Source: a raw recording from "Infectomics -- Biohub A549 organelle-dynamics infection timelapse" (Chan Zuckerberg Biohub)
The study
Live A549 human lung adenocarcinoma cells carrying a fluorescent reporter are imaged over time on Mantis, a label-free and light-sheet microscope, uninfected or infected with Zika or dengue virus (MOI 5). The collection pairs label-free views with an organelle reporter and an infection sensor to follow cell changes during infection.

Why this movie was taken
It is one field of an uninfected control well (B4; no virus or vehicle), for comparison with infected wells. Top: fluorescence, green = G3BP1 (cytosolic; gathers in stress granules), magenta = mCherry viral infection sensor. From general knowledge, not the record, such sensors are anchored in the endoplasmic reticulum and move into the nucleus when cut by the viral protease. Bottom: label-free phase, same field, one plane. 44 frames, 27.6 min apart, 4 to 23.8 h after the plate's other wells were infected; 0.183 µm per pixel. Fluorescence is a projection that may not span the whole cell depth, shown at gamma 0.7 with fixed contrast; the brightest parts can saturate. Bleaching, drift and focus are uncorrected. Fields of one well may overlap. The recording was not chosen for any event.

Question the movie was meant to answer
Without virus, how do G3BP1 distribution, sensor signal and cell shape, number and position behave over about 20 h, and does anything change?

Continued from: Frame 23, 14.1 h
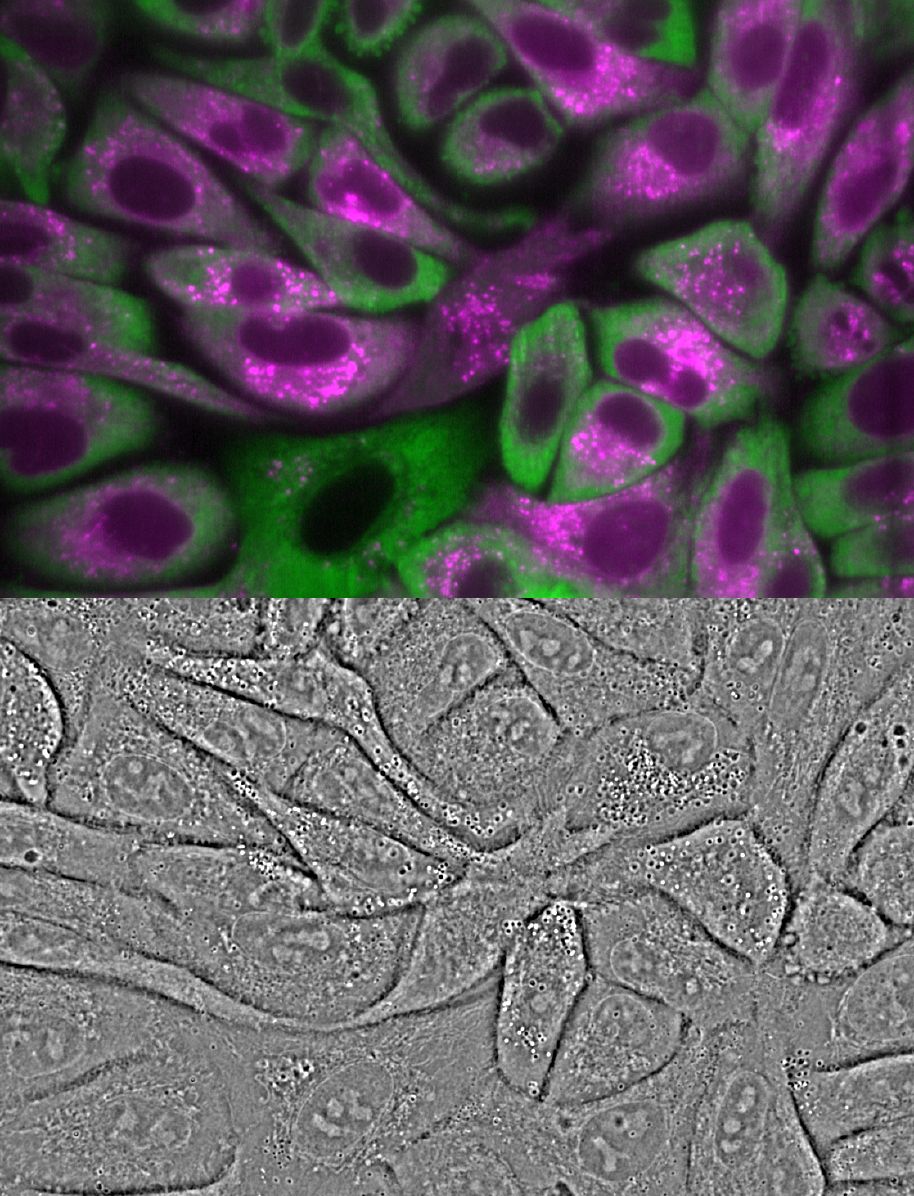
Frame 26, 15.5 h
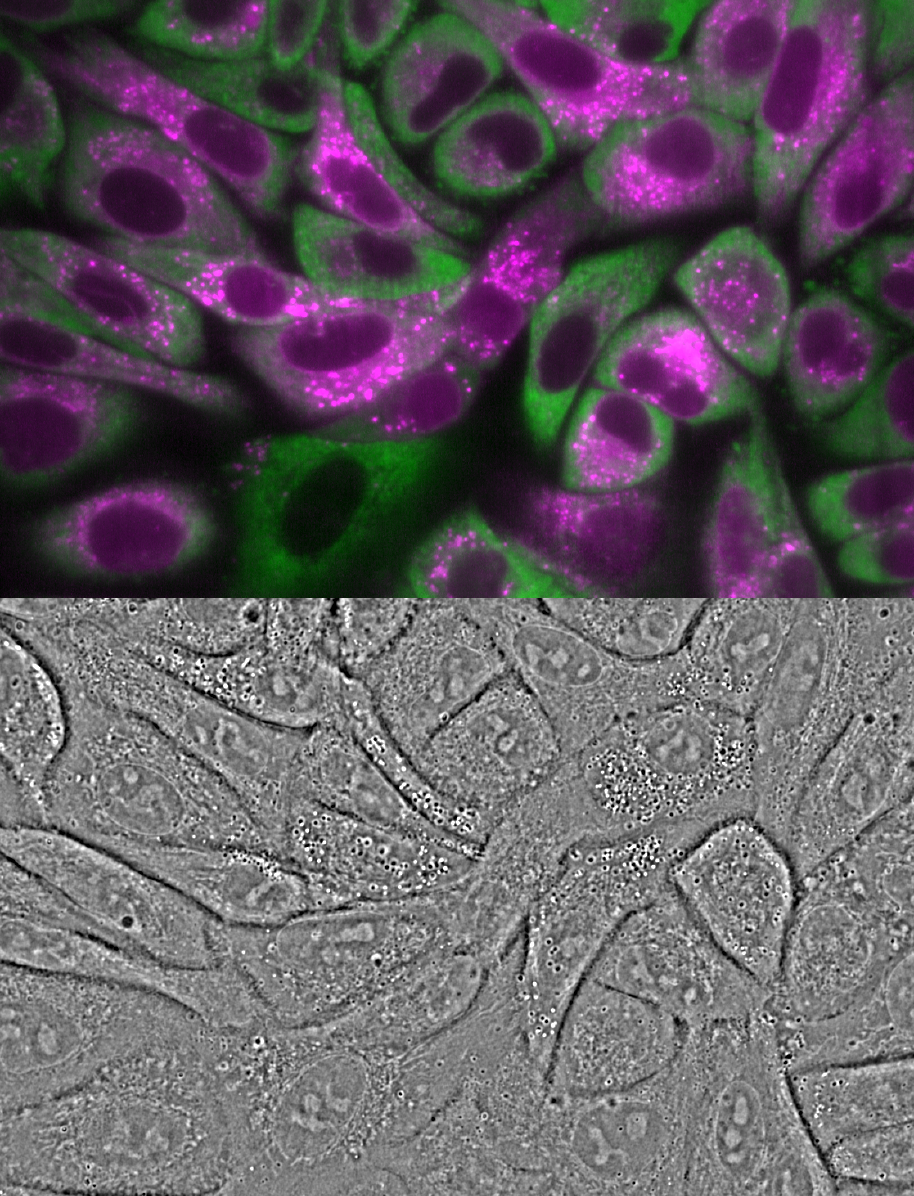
The central sensor-rich cell divides. By 14.6 h two rounded daughters lie apart, and the upper one still carries a nucleus-free lobe of cytoplasm toward its former leading end, so it was only partly rounded. This daughter also has puncta flanking a narrow sensor-poor bar, probably still-compact chromosomes. Both then flatten, and clear nuclei return by 15.5 h. Although the mother entered with two unequal nuclear lobes or nuclei, each daughter shows a single nucleus, as expected when mitosis takes apart the envelope and rebuilds it around the chromosomes. The upper daughter carries more puncta, suggesting that these deposits are divided by position rather than counted out equally.

The two small cells at the right edge also spread and regain clearer nuclei, supporting their reading as daughters. By contrast, the two-lobed nucleus in the central daughter born by 12.3 h persists over three hours later, as does the bean-shaped nucleus in the upper 10.4 h daughter, so some nuclei keep a cleft well into interphase.

The right G3BP1-rich cell pushes a broad protrusion upward again, while the left one retracts its tail and becomes compact. G3BP1 remains diffuse. Sensor blurs over the lower nucleus at 15.5 h, but phase still shows that nucleus intact, so focus is likelier than import.

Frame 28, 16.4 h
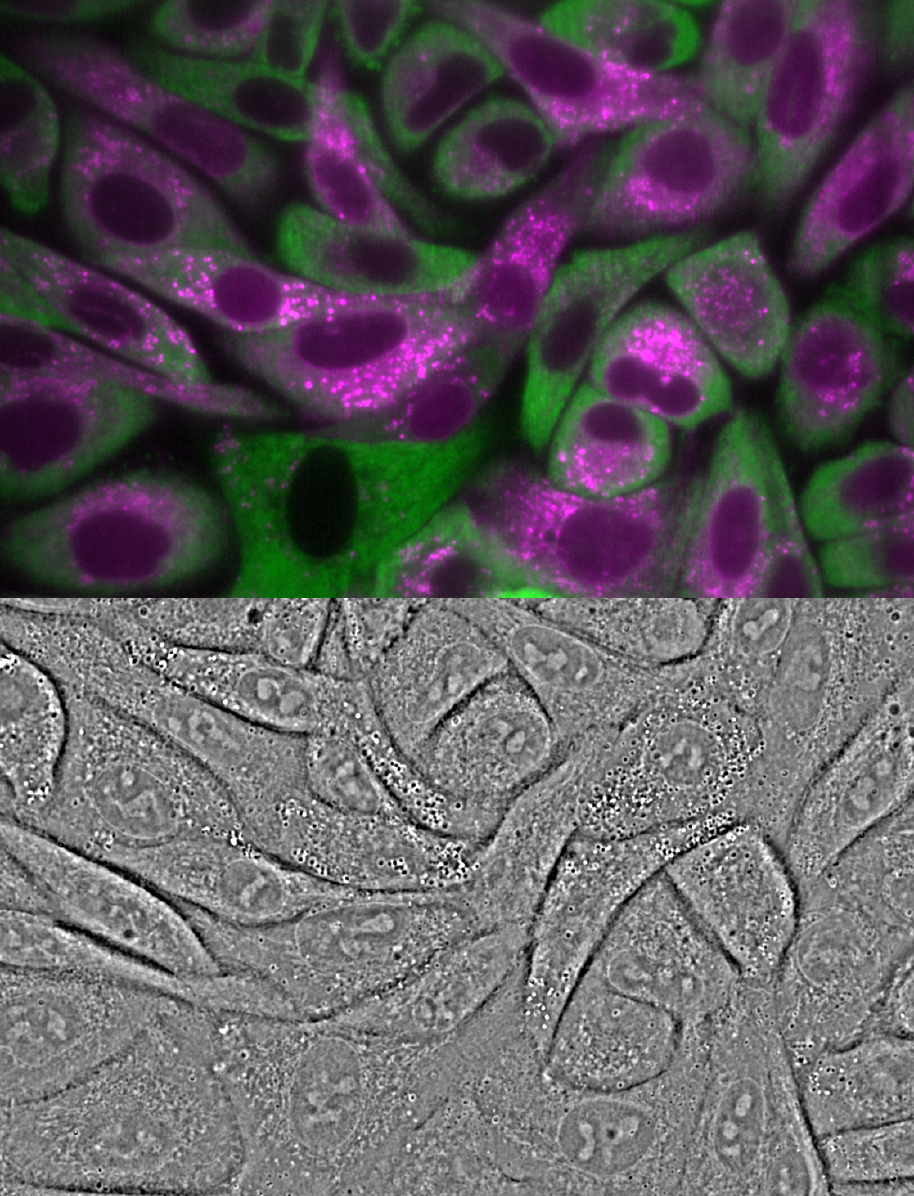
The uninfected cells spend this interval in interphase migration, with no new mitosis evident. The right G3BP1-rich cell narrows its upward protrusion and extends it along the neighbouring polygonal cell. Its refractile granules stream into the extension, suggesting that the cytoplasm moves with the advancing front. The left one elongates again after its compact phase. The upper of the two recent sensor-rich daughters stretches into a spindle, returning to migratory shape within about two hours of division. In the granular cell at upper right, the clustered granules disperse around the nucleus, probably as the cell flattens or organelle transport redistributes them. In the broad G3BP1-rich cell, the nucleus turns while the body stays spread, its long axis going from about 55° to about 85° from horizontal.

The two-lobed nucleus persists, with its lobes still joined and puncta gathered on one side, so this is a stable interphase shape over several hours.

The lower nucleus that was blurred by sensor sharpens, with puncta fanning out beside it, supporting focus over import. Dimmer puncta at upper left may likewise reflect focus. G3BP1 stays diffuse; in the broad lower cell it looks brighter, but this restores the level seen before the blurred 15.5 h frame.

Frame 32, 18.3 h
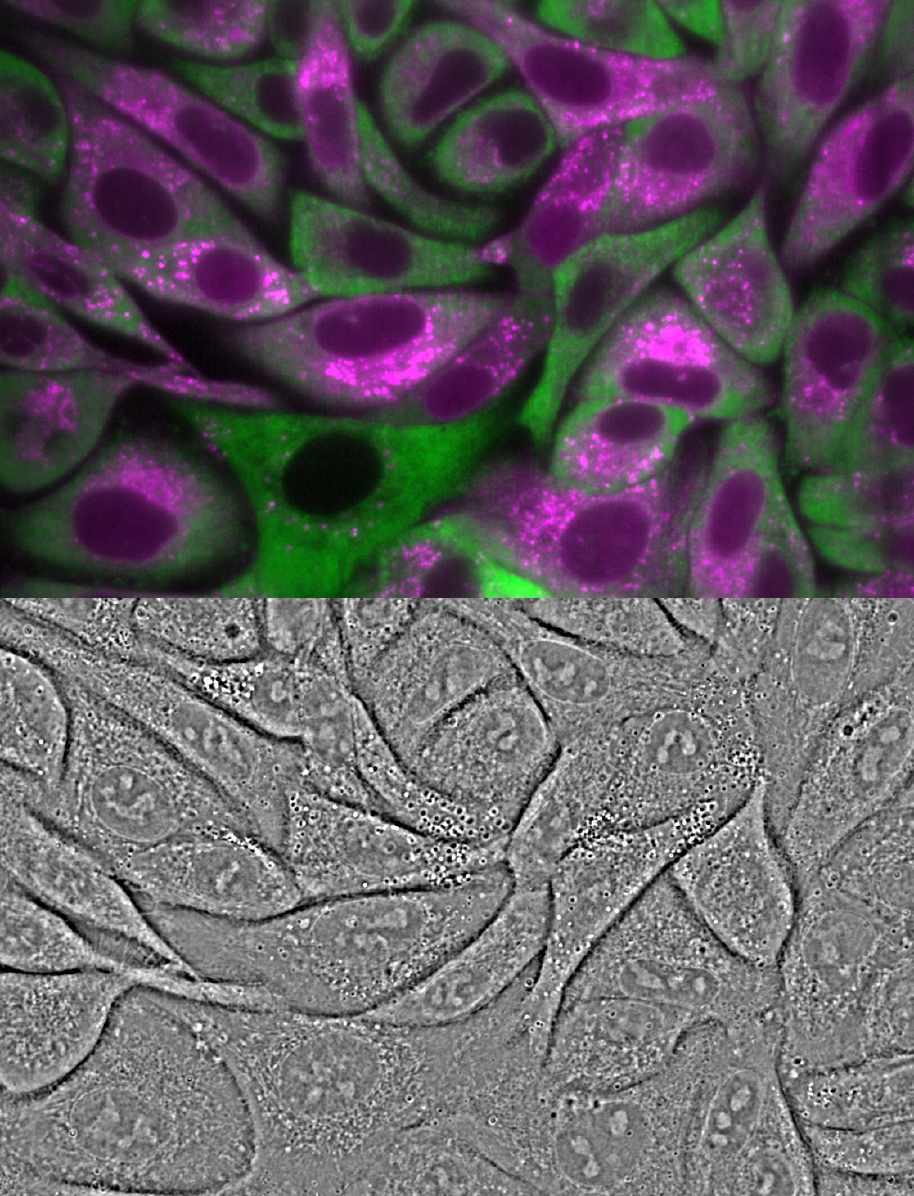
The uninfected cells keep migrating, and one is probably entering mitosis. The left-edge cell above the broad oval one has a clear nucleus through 17.8 h. By 18.3 h it has drawn in its margin and sensor puncta crowd its centre with no nuclear outline, as in the earlier mitotic entries. The next frames must confirm this, since membrane over a nucleus can look similar.

The broad G3BP1-rich cell now turns its nucleus much faster, while its body stays spread. The long axis swings about 70° between 16.4 and 16.9 h, is nearly horizontal by 17.4 h, is upright again at 17.8 h, then tilts. In other cells, dynein pulling through microtubules drives such rotation; the frame interval leaves direction uncertain.

The two-lobed nucleus fills in its cleft and becomes a bar, so its lobes are at least partly a reversible deformation.

The upper sensor-rich daughter advances away from its sister, and a gap widens at left, probably by retraction. G3BP1 remains diffuse.

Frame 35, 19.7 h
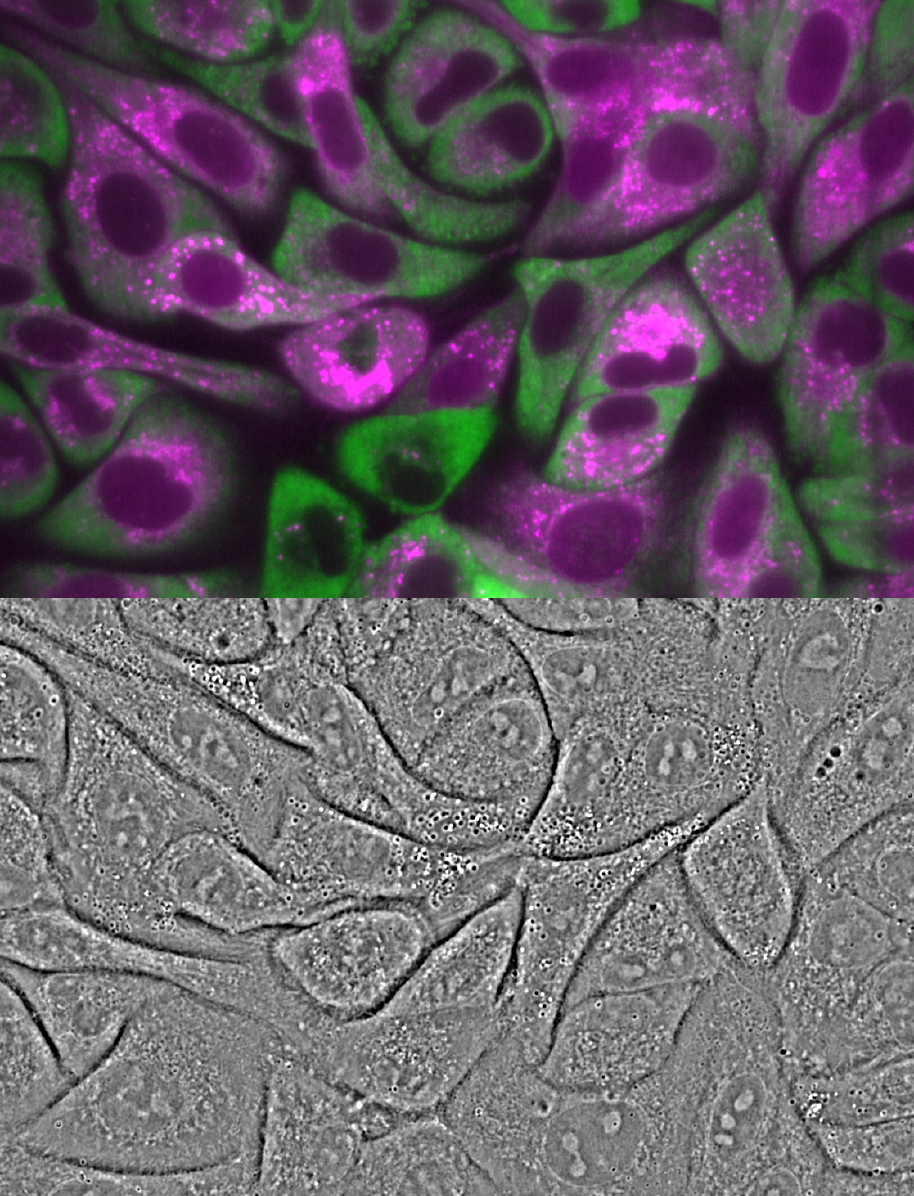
Two uninfected cells complete division and a third enters mitosis, with no visible stress response. The left-edge cell is two rounded daughters by 18.7 h, confirming its suspected mitotic entry, and both are flattening with clear nuclei by 19.7 h.

The broad G3BP1-rich cell, whose nucleus had been turning, loses its nuclear outline by 18.7 h while its body is still spread. G3BP1 floods the former nuclear space, as expected when the envelope breaks down. By 19.2 h it is two separated daughters with curved G3BP1-poor zones, probably compact chromosomes or re-forming nuclei. By 19.7 h they are angular and re-spreading, and their nuclei exclude G3BP1 again. The earlier rotation may have been part of preparation for mitosis, though the timing alone cannot show this.

The central puncta-rich cell keeps its nucleus through 19.2 h, then rounds by 19.7 h. Puncta ring a sensor-poor centre, probably a forming spindle region.

The two-lobed nucleus deepens its cleft again, so its deformation fluctuates rather than resolving.

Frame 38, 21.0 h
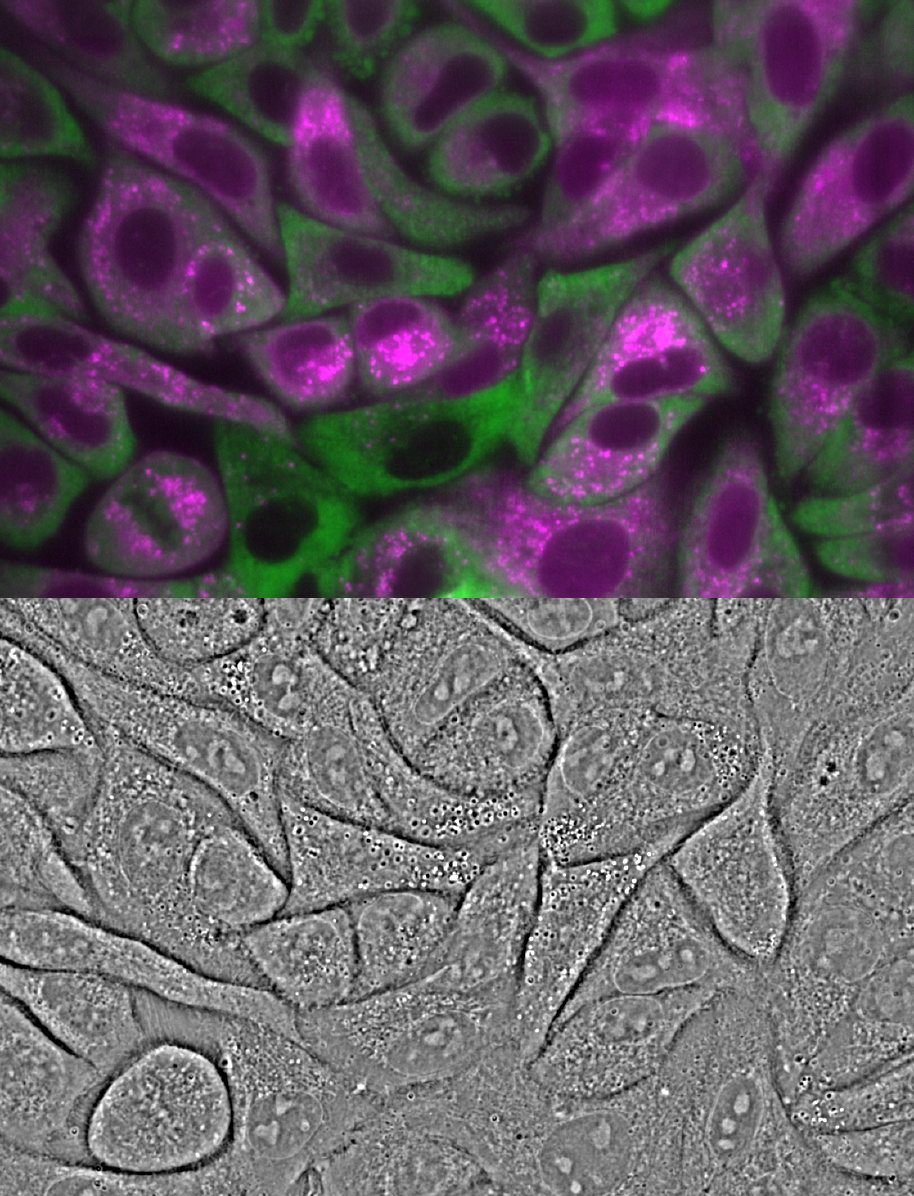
The uninfected cells keep cycling, with one division finishing and another beginning. The central puncta-rich cell is two rounded daughters by 20.1 h, confirming its mitosis. Both inherit large sensor clusters, which stay beside the nuclei as these enlarge and the daughters flatten by 21.0 h.

The broad lower-left cell still has an intact nucleus at 20.6 h, yet by 21.0 h it is round with a narrow central bar that excludes both markers, probably chromosomes at metaphase. Rounding, envelope breakdown and apparent alignment thus fit within one frame interval. G3BP1 occupies the zone beside the bar while sensor puncta lie farther out on both sides, again suggesting that the spindle admits cytosol but excludes ER-associated material.

The G3BP1-rich sisters spread into the open space below centre, their nuclei smoothing. G3BP1 dims in the lower one, probably because it thins, and stays diffuse without evident granules. At left, the cell with ringed puncta withdraws its long process against its larger neighbour. The two-lobed nucleus remains notched.

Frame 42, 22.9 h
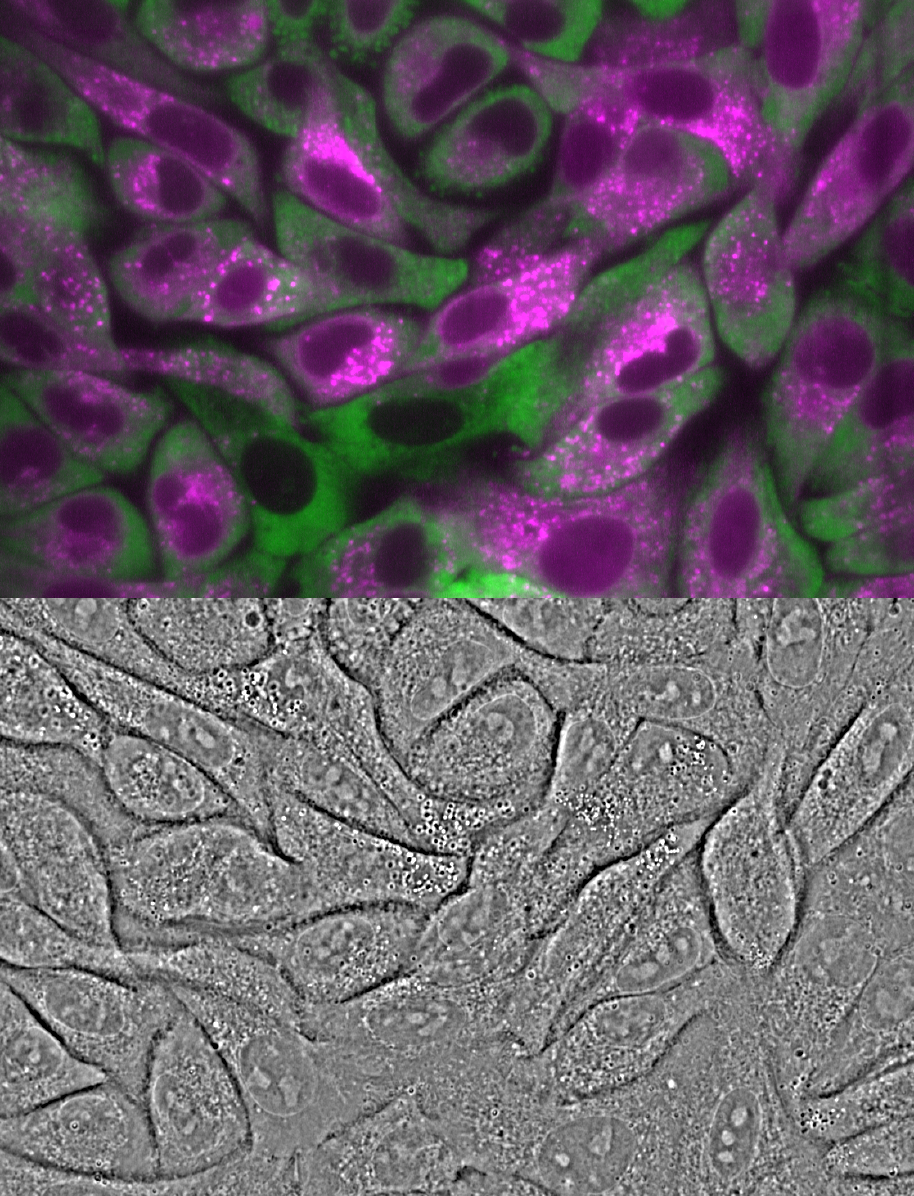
The uninfected cells keep dividing without visible stress granules. The lower-left metaphase cell is two rounded daughters by 21.5 h, confirming its aligned chromosomes, and both re-spread by 22.0 h. In the right daughter the returning nucleus is lobed, with sensor puncta packed into its cleft.

The broad left cell beside the ringed-puncta cell follows. Its nucleus turns patchy at 21.5 h while the body is still spread. By 22.0 h it is a sphere with puncta pushed to the periphery. A narrow bar that excludes G3BP1, probably chromosomes, lies toward one end of a sensor-free zone otherwise filled with G3BP1. So they are either aligned off-centre or already starting to separate with the second set unresolved. By 22.4 h two daughters have nuclei re-forming, and by 22.9 h the lower one is spreading against the ringed cell.

The right puncta-rich sister stretches into a spindle with its puncta massed on one side of the nucleus, while the left stays oval. In the persistent two-lobed nucleus, too, puncta occupy the notch. Perhaps membranes gathered by microtubules near the centrosome help indent nuclei, though they may simply settle into existing clefts. G3BP1 remains diffuse in cell bodies.

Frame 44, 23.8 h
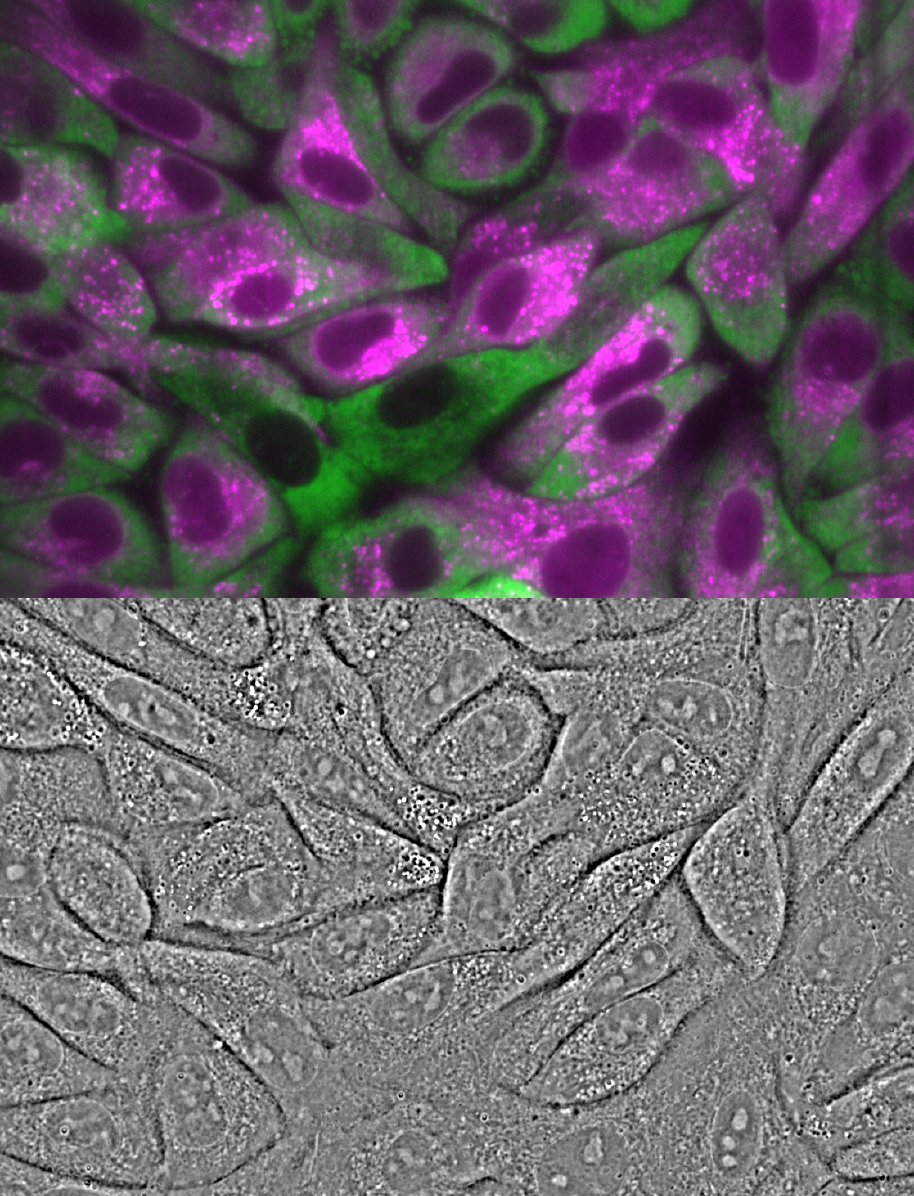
The uninfected cells end the recording still re-spreading after division and with no visible stress response. In the lower-left daughter with the cleft nucleus, the lobes merge into a smooth oval by 23.8 h while the body broadens and the puncta fan out to one side. That cleft was therefore transient post-mitotic shape, about two hours after division. The older two-lobed nucleus stays notched as its cell lengthens. The upper daughter of the latest left division flattens around a clear nucleus; its sister spreads over the ringed-puncta cell, probably hiding its own nucleus.

The G3BP1-rich sisters widen into the gap, and the upper one's nucleus tilts. The left oval cell becomes compact with puncta over its centre; this may be mitotic entry, but the movie ends before that can be tested.

Across about 20 h, G3BP1 left the cytosolic pattern only when mitosis opened nuclei, with no sustained stress granules. Sensor puncta and weak nuclear signal persisted without lasting nuclear accumulation, while repeated division crowded the field: the baseline for infected wells.

